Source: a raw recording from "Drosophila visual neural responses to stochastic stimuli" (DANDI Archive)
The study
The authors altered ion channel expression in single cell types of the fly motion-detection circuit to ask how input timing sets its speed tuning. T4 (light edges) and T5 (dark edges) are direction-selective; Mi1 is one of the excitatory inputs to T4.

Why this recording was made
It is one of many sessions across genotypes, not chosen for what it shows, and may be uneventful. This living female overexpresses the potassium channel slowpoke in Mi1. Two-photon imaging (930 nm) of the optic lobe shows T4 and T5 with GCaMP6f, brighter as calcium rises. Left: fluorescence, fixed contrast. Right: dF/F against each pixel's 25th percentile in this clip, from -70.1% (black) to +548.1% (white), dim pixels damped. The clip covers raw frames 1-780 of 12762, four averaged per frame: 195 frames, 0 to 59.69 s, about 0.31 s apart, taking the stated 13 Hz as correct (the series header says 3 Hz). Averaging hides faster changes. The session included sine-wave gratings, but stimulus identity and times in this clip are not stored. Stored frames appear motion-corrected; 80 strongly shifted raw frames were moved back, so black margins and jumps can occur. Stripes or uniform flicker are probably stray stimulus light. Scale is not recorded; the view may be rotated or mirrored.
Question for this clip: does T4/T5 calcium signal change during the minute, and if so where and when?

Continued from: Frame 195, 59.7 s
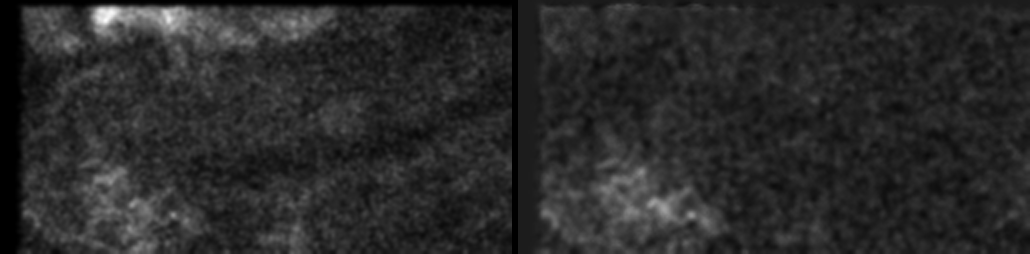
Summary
T4 and T5 cells each compare inputs from neighbouring points in visual space, and motion in a cell's preferred direction raises its calcium. Their retinotopic columns should therefore light in turn as an edge crosses the fly's view.

Here the population was mostly near rest, with brief, travelling calcium waves. A first began at about 10.5 s during brain movement, ran from one side margin to the other until 12.9 s and was nearly gone by 14.8 s. A second, faint at 23.1 s, went the same way until about 24.9 s. A third entered from the opposite side at 32.3 s and travelled back until 34.8 s; a fourth did the same from 44.6 to 46.8 s, joined by neurites across the dark gap. A fifth entered at 59.1 s in the first direction and was cut off by the clip's end. The first four crossed about a third of the field per second. Sites within them often dimmed within about 0.6 s, as expected when calcium entry stops and GCaMP6f unbinds. Brain movement produced other changes, notably at 4.9 to 6.2, 9.2 to 11.1, 28.6 to 30.8, 52.0 and 54.2 to 58.5 s.

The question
Yes, the signal changes, in five travelling rises (10.5 to 12.9, 23.1 to 24.9, 32.3 to 34.8, 44.6 to 46.8, and from 59.1 s) along narrow strips of neuropil, away from the bright edge structures. The first two use a strip farther from the dark gap, the third and fourth the adjacent strip beside it. The frames at 33.8 and 45.8 s are strongest, because active knots stand out and move much farther than the edge anatomy. The start of the first wave is tentative because the plane was shifting. Weaker patches, such as those at 21.5, 27.7 and 36.9 s, are local and less certain. The exact layers, T4 versus T5, the stimulus and slowpoke's effect cannot be determined.

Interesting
1. The waves are probably driven by a shared stimulus programme. Five other flies from this dataset, including a genetic control, show bursts on a similar schedule: their average activity matches this fly's best (correlation about 0.8) about a second later, though two of the five match only weakly alone. The third wave runs the same way across the image in all five. Spontaneous activity would not be expected to line up like this. Confidence is high that timing is shared, moderate that moving edges or bars are the cause. Test it with the logged stimulus and darkness controls.

2. Opposite sweeps use adjacent strips. While one strip is active, its neighbour at the same place along the band is much weaker, usually near baseline. Adjacent lobula plate layers 1 and 2, or 3 and 4, carry opposite preferred directions (PMC5582866), so these strips may be such a pair. Confidence is moderate, from two sweeps each way with unknown contrast polarity. Test it with gratings in four directions and layer markers.

3. A weaker response sometimes accompanies the main wave across the dark gap, level with the front at 11.4 s and moving the same way from 44.9 to 46.8 s. Another layer, or dendrites and terminals of related cells, may share a retinotopic position. Confidence is moderate. Test it with volumetric imaging and separate T4 and T5 drivers, using edges at set speeds to compare slowpoke flies with controls.

